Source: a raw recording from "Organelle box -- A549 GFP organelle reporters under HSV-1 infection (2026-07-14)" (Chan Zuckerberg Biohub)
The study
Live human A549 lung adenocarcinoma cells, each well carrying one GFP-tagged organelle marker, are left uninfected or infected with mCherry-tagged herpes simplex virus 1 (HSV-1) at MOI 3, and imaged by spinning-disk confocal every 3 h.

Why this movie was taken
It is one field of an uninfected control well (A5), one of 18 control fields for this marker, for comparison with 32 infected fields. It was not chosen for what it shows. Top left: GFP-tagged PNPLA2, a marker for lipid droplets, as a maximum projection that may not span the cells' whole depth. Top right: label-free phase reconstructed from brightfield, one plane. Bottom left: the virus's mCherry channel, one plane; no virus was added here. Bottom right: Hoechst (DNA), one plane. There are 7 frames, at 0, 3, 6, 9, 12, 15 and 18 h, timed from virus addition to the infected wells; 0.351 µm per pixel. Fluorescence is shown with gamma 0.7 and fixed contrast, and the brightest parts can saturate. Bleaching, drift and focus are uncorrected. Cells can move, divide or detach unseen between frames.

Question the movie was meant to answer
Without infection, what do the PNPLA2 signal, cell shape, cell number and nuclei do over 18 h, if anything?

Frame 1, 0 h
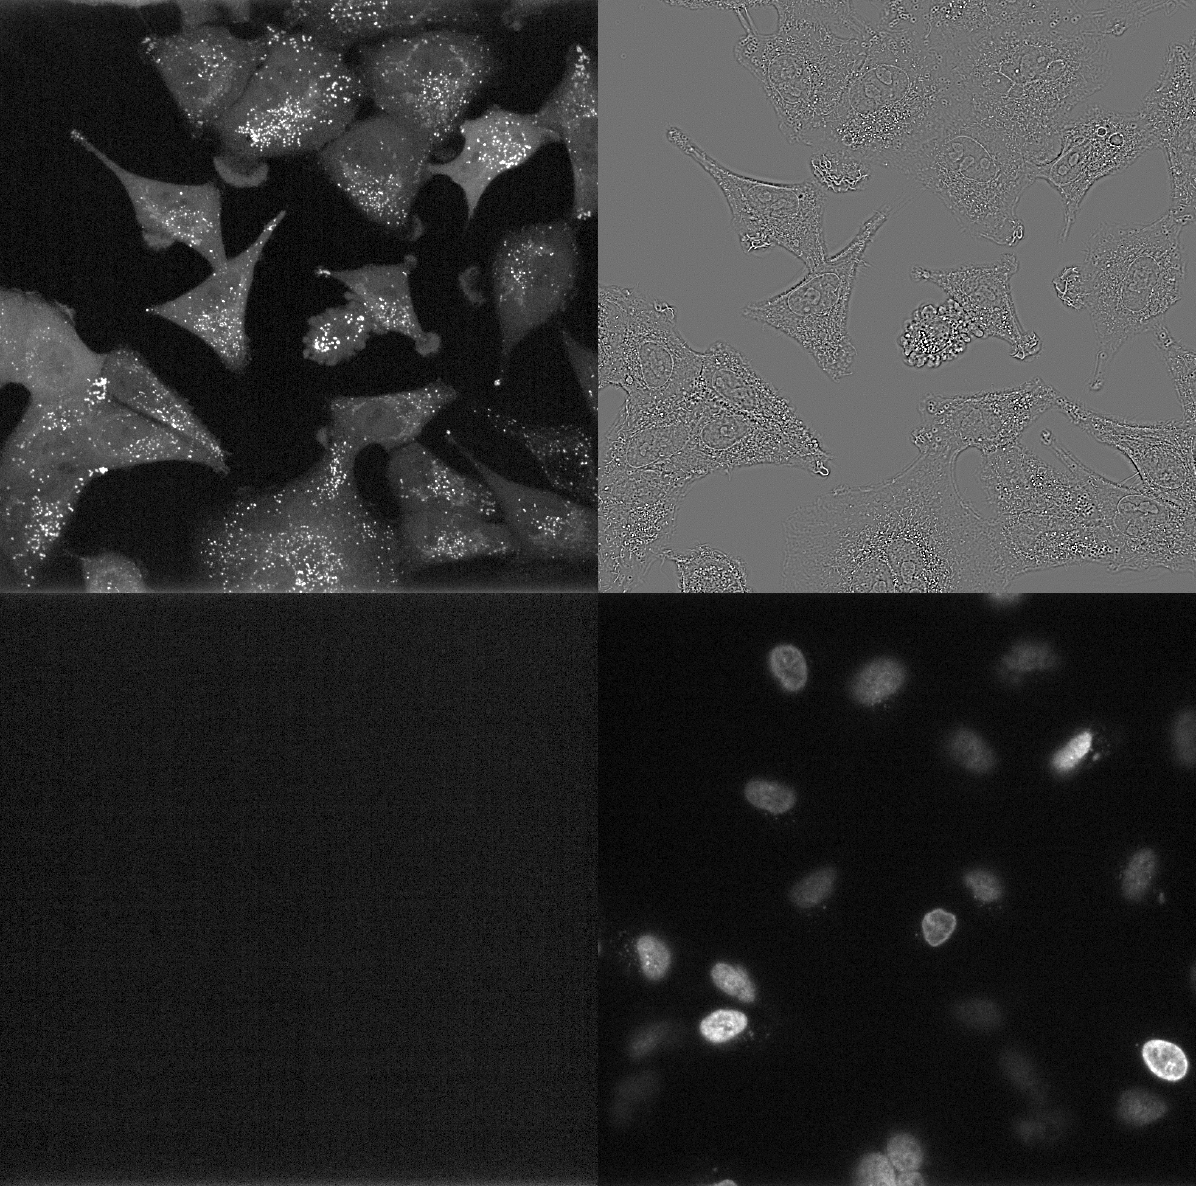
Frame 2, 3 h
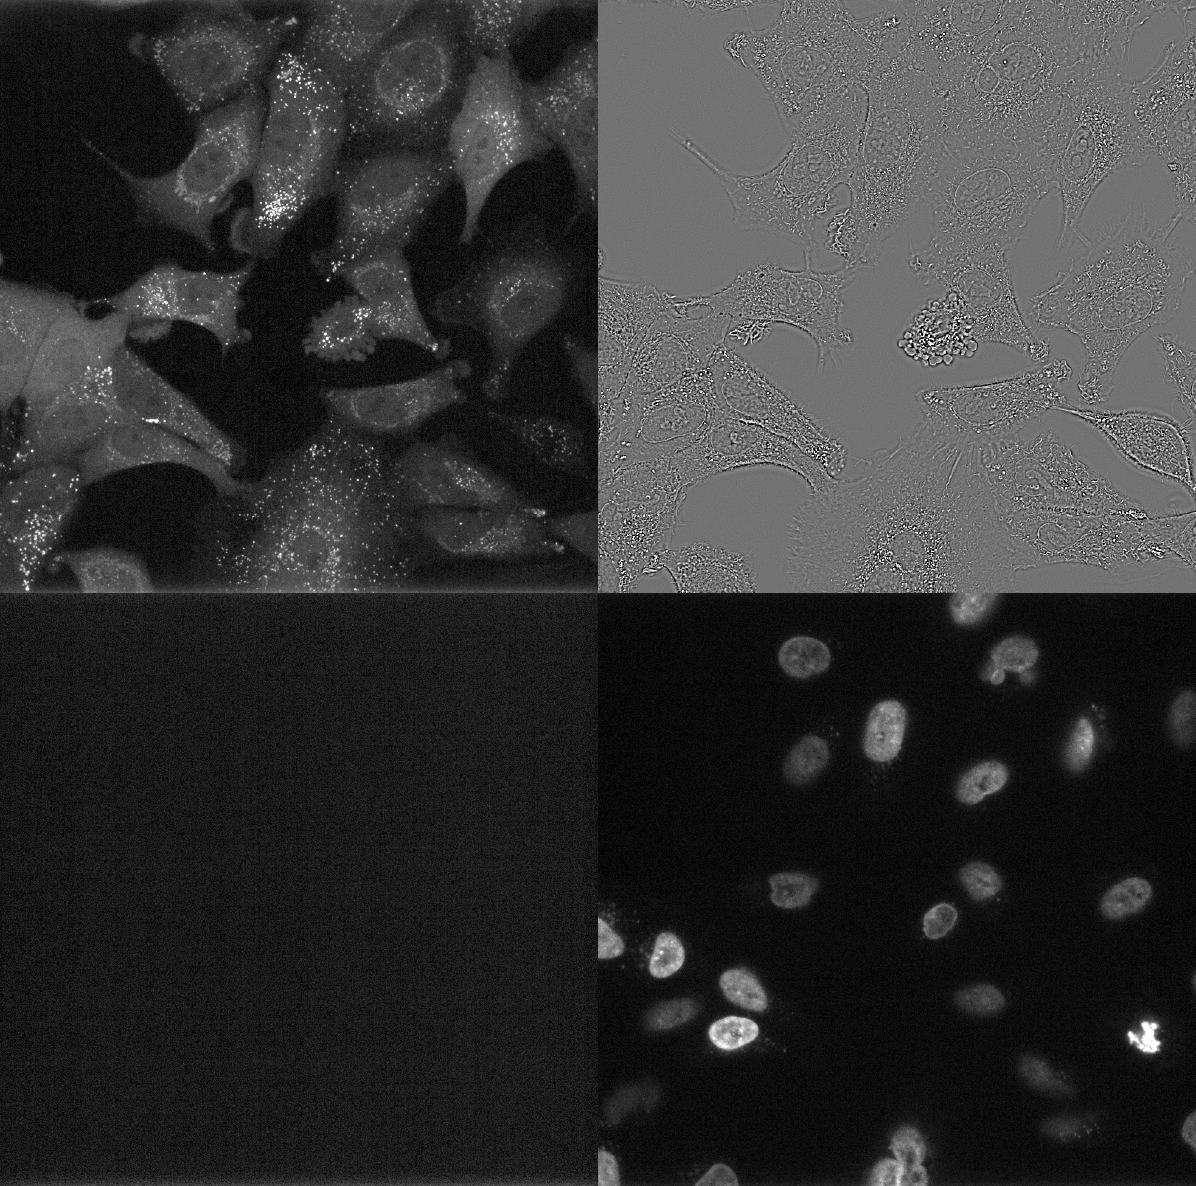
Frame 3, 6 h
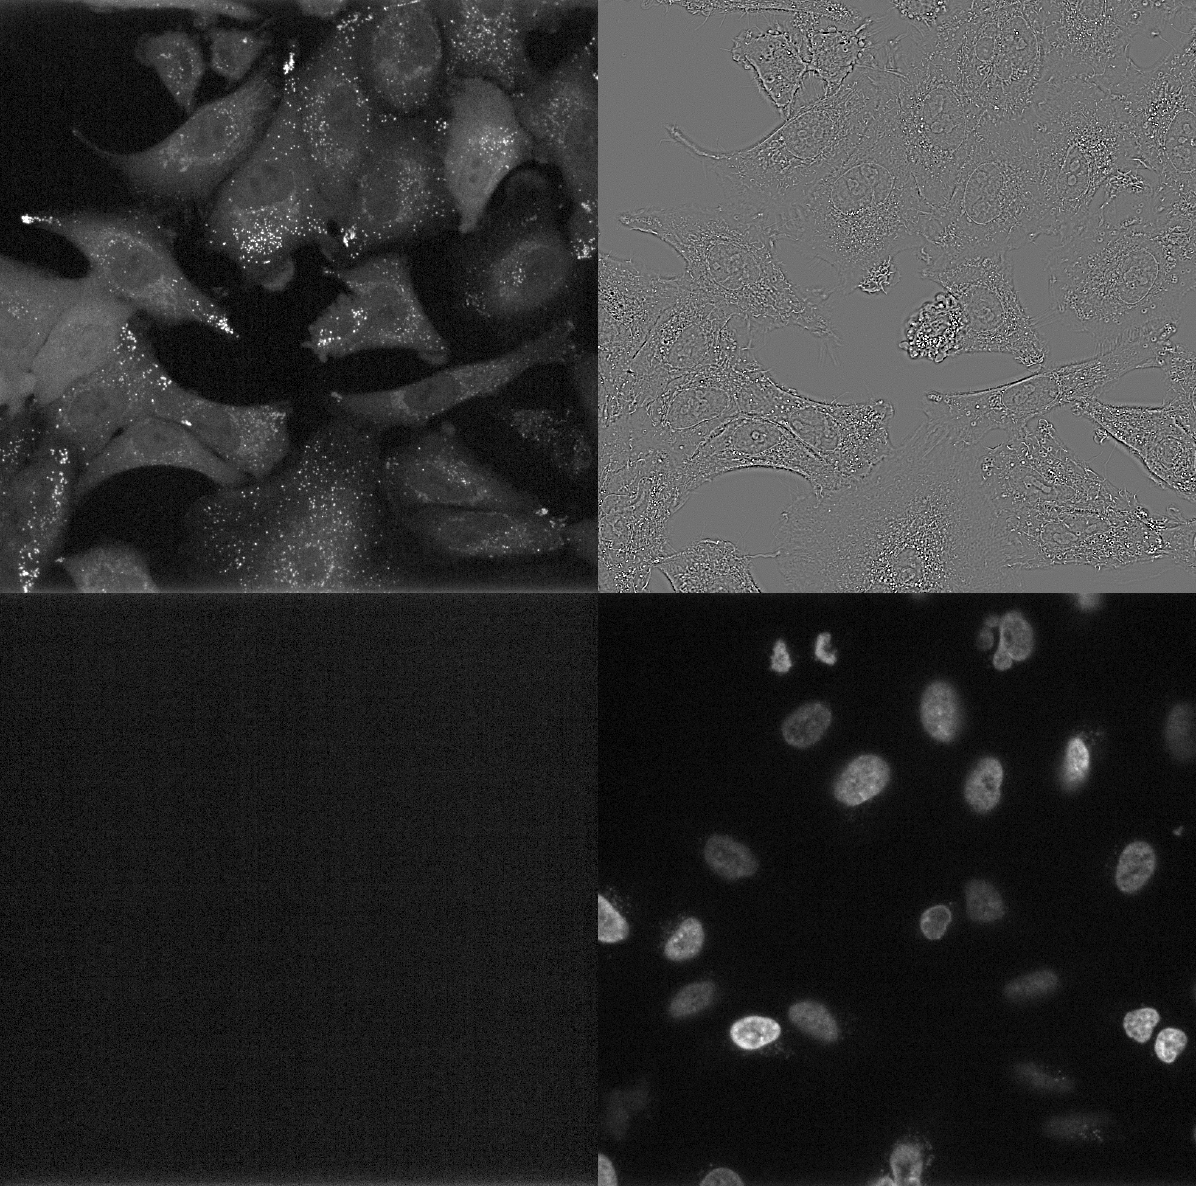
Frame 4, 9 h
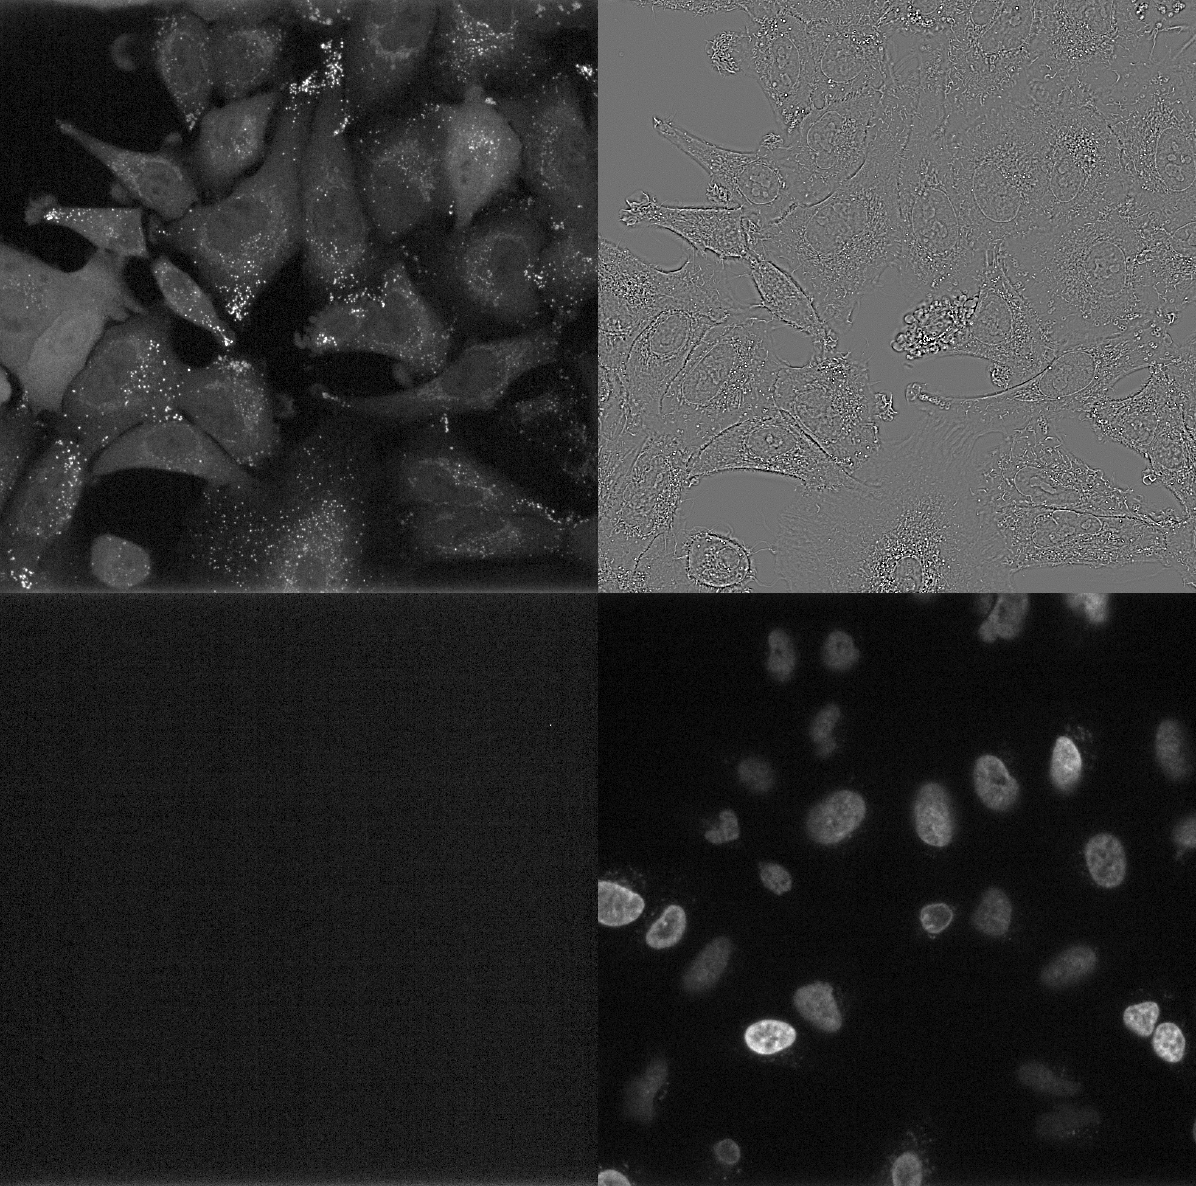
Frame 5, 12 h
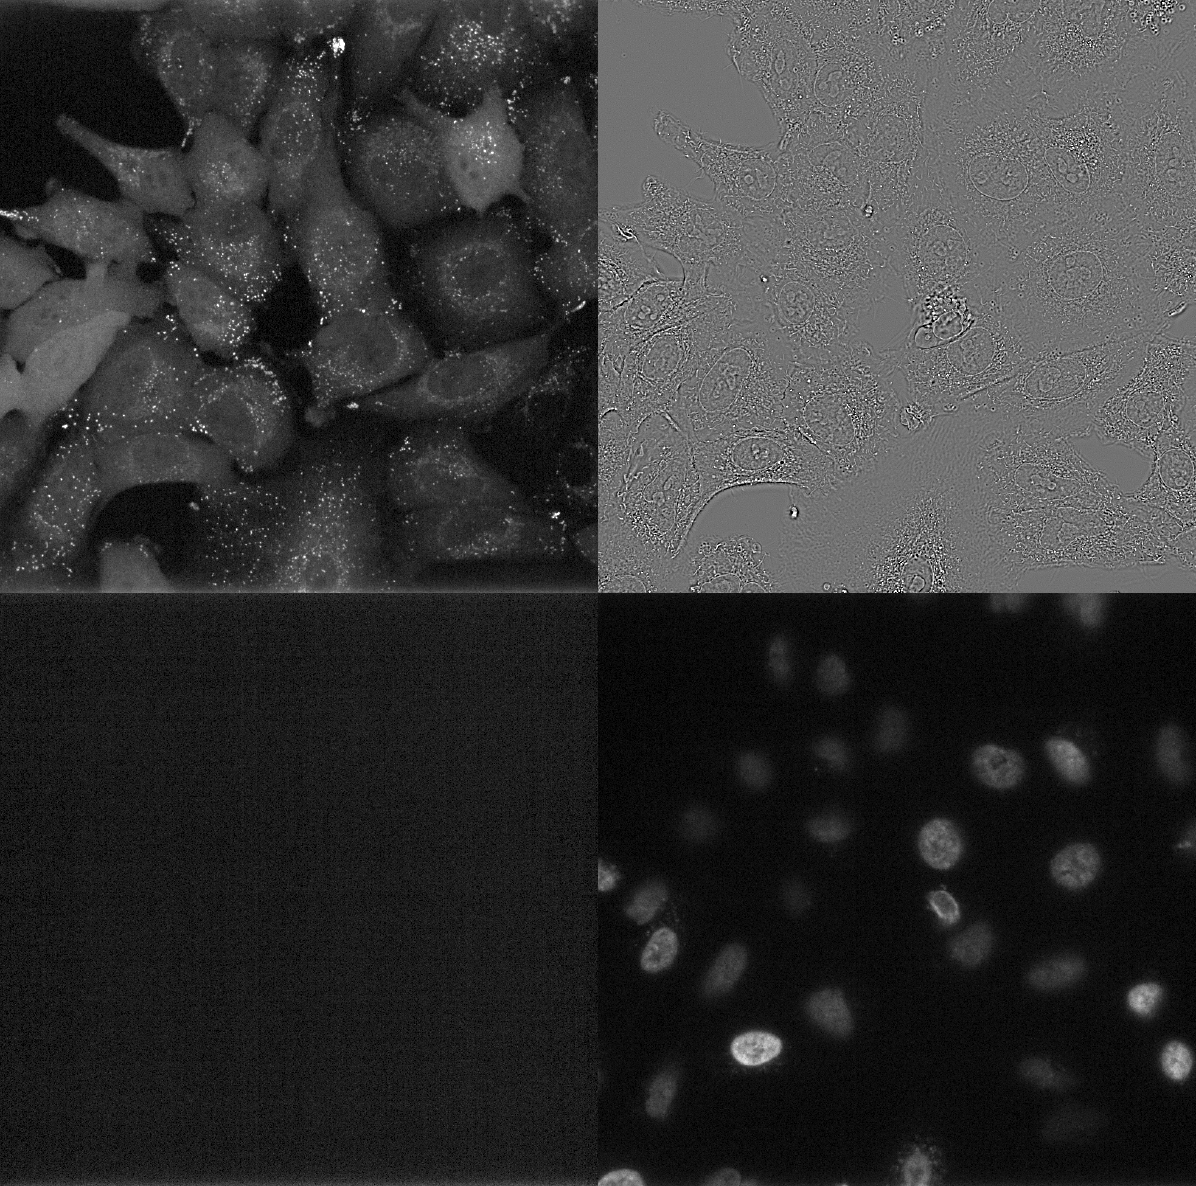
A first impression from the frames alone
PNPLA2 leaves or loses its bright puncta early in uninfected cells while the cytoplasmic pool largely persists. The frames show bright, clustered puncta at 0 h that are finer and dimmer by 3 h and remain weak to 18 h. By the earlier measurements, summed puncta signal falls to about a third while haze per cell area falls by less than a fifth. Three other uninfected fields fall to just under half. Two pools of one fluorophore losing signal so unequally argues against uniform bleaching alone. The steepest fall is in the first interval, before the sheet closes, so crowding alone fits poorly. Inference: the cells may consume droplets or release PNPLA2 from them after handling or a medium change at the start. It matters because the same loss in infected wells could be mistaken for a virus effect.

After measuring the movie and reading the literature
Fat-droplet marker spots fade early without virus
In uninfected lung cancer cells the bright spots of a fat-droplet marker lose signal faster than its diffuse glow, in 18 of 19 tracked cells over the first 3 hours and then levelling off, but these images cannot tell whether droplets shrink, the marker leaves them, or the imaging dims them.

The tests that would decide the cause cannot be run here: full-depth stacks, a neutral-lipid dye, untagged cells, and fields first imaged at 3 h or later. The cause is therefore open.

PNPLA2 (ATGL) is a lipase with droplet and cytosolic pools. In this uninfected field its bright puncta weaken from 3 h on. Puncta relative to haze falls to .69 at 3 h and .38 at 18 h, while haze per area falls 26%; the reader's "cytoplasmic pool largely persists" is a little generous. With a threshold scaled to haze, all four control fields still end lower, at .47, .81, .68 and .73. This movie is the extreme.

Following nuclei between frames, the haze-scaled ratio falls in 18 of 19 control cells at 0-3 h and 18 of 20 at 3-6 h, then in 21/31, 17/42, 21/30 and 17/39. Later intervals near one half show that the method does not simply produce falls. An early phase followed by near-levelling fits poorly with one-component bleaching at a constant dose, and dimming frame 1 uniformly does not reproduce it. A large flat cell of constant area loses about half its ratio, so crowding and division are not sufficient. A hand-boxed B5_0 cell did not fall.

Several measurements favour imaging. The first step is larger in A5 (medians .66, .62) than in B5 (.80, .90; only 6 cells), and haze drops at the same time only in A5. Between frames, field-level puncta/haze moves opposite to Hoechst (r=-.80; -.57 scaled). At 12 h all controls show a joint Hoechst dip and haze rise. Against imaging, the net Hoechst change predicts a rise to 1.08-1.14 and per-cell changes do not correlate. Hoechst is a single plane and only a proxy.

Could the projection have produced it? Possibly in part. The maximum projection may not span the cells, so a shifted stack or flattening cells could lose puncta unequally. Saturation at 0 h would only hide loss. Fast-bleaching autofluorescent granules also remain possible: the brightest-haze cell has almost no puncta above noise.

Infected cells fall in 11/14 at 0-3 h but 5/14 at 3-6 h; field ratios at 9 h overlap closely with controls. So a fall in infected wells needs matched controls, but identical kinetics are not shown.

I give ordinary droplet turnover or release about 45%, imaging about 40%, shape and dilution about 15%. No paper accompanies the record. The nearest opened paper, PMC11721518, concerns starvation lipolysis; only this time course is new. Interest is low.

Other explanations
1. Imaging as main cause (about 40%): a shift of plane or z-window, or a fast-bleaching component within puncta. For: the interval correlations, the A5-specific haze step and the common 12 h jump. Against: Hoechst predicts the opposite net change, and per-cell Hoechst change does not correlate with puncta change (Spearman -.002, n=181). Hoechst is one plane and imperfect, so a z-window shift it misses is not excluded. Within this rival, some puncta may be green autofluorescent granules that bleach fast then plateau. For: the brightest-haze cell shows residuals near noise (99th percentile 118-132 from 9 h), and late puncta do not rise with haze. Against: at 0 h puncta are stronger in moderately bright areas (thickness confounds). Needs untagged cells.

2. Uniform GFP bleaching alone: disfavoured, but it probably contributes, since the bright cell's haze falls 700 to 513 from 3 to 18 h.

3. Division, crowding and spreading as main cause (about 15%). For: nuclei 22 to 37, area 55 to 85%. Against: tracked cells fall before the sheet closes, and the flat cell falls at constant area. Shape change could still shift haze in a projection.

4. Virus: impossible for this uninfected well. Infected tracked cells fall 11/14 at 0-3 h but only 5/14 at 3-6 h, against 18/20 in controls. So infected wells are not shown to be identical, although field ratios at 9 h are near (.57-.62 infected, .61-.69 control).

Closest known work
Nearest: PMC11721518 (opened, passages). GFP-ATGL FRAP shows a fast cytosolic and a slow droplet fraction, in a study of starvation-driven ATGL lipolysis. Same: two pools. Differs: not an 18 h record of unperturbed A549 cells.

PMC3669214 (opened, passages): PNPLA-family GFP fusions in oleate-fed, fixed HeLa with droplet and cytoplasmic pools. No time course.

PMC8280141 (opened, passages): Bodipy droplets rise after HSV-1 in astrocytes against mock. Other cell type and dye, opposite direction.

PMC13116223 (opened, passages): A549 lipid change over up to 25 days of culture, with triacylglycerol accumulating. Other timescale and direction.

PMC12547238 (opened, passages): cancer cells including A549 use external lipid. Background only.

PMC9021865 (search result only): droplet lipolysis in lung cancer cells under glutamine deprivation.

Left as new: only the time course of this marker in these uninfected A549 wells.

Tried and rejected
- My first draft called this largely an artefact. The added per-cell test went against that and it is withdrawn.
- Hoechst as a full explanation: wrong net direction and no per-cell correlation.
- Phase at puncta as droplet readout: small and irregular (.4-9 against texture sd 26-44).
- Punctum half-width: falls 1.16 to .78 px in main; no blur, but 0 h saturation confounds it.
- Nucleus/cytoplasm haze as plane proxy: inconsistent between fields.
- Puncta by haze bin: thickness confounds.
- Hand boxes: the round B5_0 cell did not fall (117, 99, 83, 136 at 0-9 h), a counter-example; cells move, so only the flat cell is relied on.
- Could not be run: full stacks, dye, fields first imaged late, light-dose control, untagged cells.

